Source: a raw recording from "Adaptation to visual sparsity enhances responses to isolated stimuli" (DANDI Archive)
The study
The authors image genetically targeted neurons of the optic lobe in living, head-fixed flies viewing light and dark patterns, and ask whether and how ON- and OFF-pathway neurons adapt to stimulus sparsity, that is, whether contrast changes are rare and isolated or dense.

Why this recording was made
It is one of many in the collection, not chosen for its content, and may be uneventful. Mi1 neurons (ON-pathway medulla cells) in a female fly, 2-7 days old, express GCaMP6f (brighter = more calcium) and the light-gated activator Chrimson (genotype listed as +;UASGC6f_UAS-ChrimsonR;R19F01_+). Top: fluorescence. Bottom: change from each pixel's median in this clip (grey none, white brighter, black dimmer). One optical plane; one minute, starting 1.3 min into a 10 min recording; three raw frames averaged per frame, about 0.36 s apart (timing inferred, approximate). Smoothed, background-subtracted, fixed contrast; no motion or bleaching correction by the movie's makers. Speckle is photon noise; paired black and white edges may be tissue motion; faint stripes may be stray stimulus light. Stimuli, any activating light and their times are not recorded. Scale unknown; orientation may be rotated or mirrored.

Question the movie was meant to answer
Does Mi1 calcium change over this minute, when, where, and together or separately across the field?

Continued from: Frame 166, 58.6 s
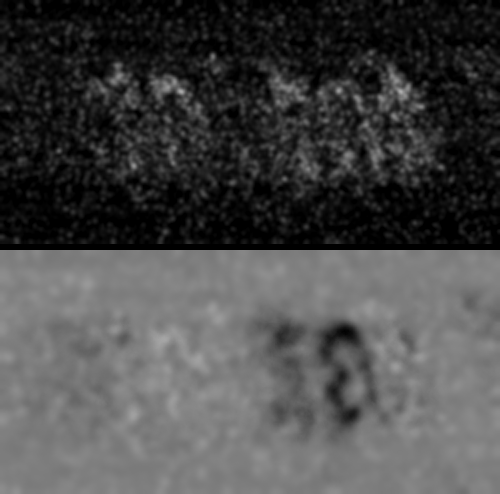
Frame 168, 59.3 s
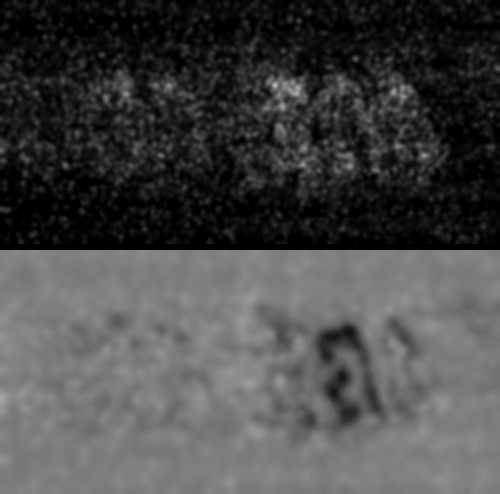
The tall-arch Mi1 stays at just under half of its median, most likely because its column still receives little ON drive, with L1's inhibition keeping its calcium low. Its outline and dark interior persist beneath the photon noise, so the cell has dimmed in place; a slight change in depth may add to the loss.

The neighbouring columns show only small changes. The inner column recovers a little as its superficial swelling brightens. The outermost column's swelling flares at 58.9 s and is dimmer one frame later, with a dark streak along its edge, and the far half slips slightly. Changes this small and brief are within what noise and minor tissue shifts could produce.

Over the minute, Mi1 calcium very probably did vary. It first fell almost to nothing twice across the whole row, returned column by column, and peaked in sequence along the row in both directions. It then changed more slowly, with a long rise from about 35 s strongest in the neurite-bearing group. The arches stayed nearly in place through most of this, so movement is a secondary contributor. Without stimulus times, the causes remain inferred.

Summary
Mi1 neurons carry ON signals through the fly medulla, one cell per visual column. From other work, brightening lifts glutamatergic inhibition from L1, Mi1 depolarises, and GCaMP6f reports the calcium entry. Here the row of Mi1 arbors starts above median across both halves (0.0 s) and then fluctuates over about a second. Around 5 and 11 s the signal falls to about 0.1 to 0.2 of median in every column, with a time constant near 0.8 s. The arches remain traceable in place during both falls, so these are probably near-complete calcium losses. Both recoveries begin at the ends of the row. From 8.2 to 9.6 s a peak travels from the far end through the neurite-bearing group into the patch beyond; from 17.4 to 19.2 s one travels the opposite way. A shared transient follows at 19.9 s. After about 22 s changes are slower. From about 35 to 49 s the neurite-bearing group stays raised while the far half changes less. After 50 s the group declines, and the tall arch dims in place to about 0.4 of median.

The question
The movie answers this largely. Mi1 calcium changes, both together and separately. Shared change is clearest in the falls near 4 and 11 s, and in the rises near 16.3 and 19.9 s. Separate change is clearest in the two sequences along the row, in the recoveries that begin at its ends, and in the long rise from about 35 to 49 s. The arbors stay within a small distance of their usual places, except for brief sideways shifts near 18.8 and 32.7 s. Focus changes may still exaggerate single processes and the slow decline after 50 s. What caused the changes cannot be settled without stimulus times, and small depth changes need a calcium-independent marker. Adaptation to sparsity cannot be judged.

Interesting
1. Peaks cross the row in opposite directions, each taking about one and a half to two seconds. An ON feature moving across the retinotopic map in two directions would do this. Confidence in the sequences is fairly high, and in the cause moderate. Mapping each column's receptive field and replaying the stimulus would test it.

2. The neurite-bearing group stays raised for about 14 s, unevenly. Since Mi1 calcium decays to a plateau within 2 s of a light step (PMC6845231), this could mean repeated input on a plateau, or a slow change in excitability or behavioural state. I am moderately confident in its calcium origin. Imaging in darkness and under steady light, with walking or leg movement recorded and focus tracked, would separate these.

3. Two near-complete falls about six to seven seconds apart decay alike and recover in the same order, ends before centre. A repeated dark period followed by light reaching some columns first would explain this. Confidence in the calcium loss is fairly high; a regular cycle is doubtful, because no third such fall followed. Stimulus timing, or a red structural marker imaged alongside, would test it.

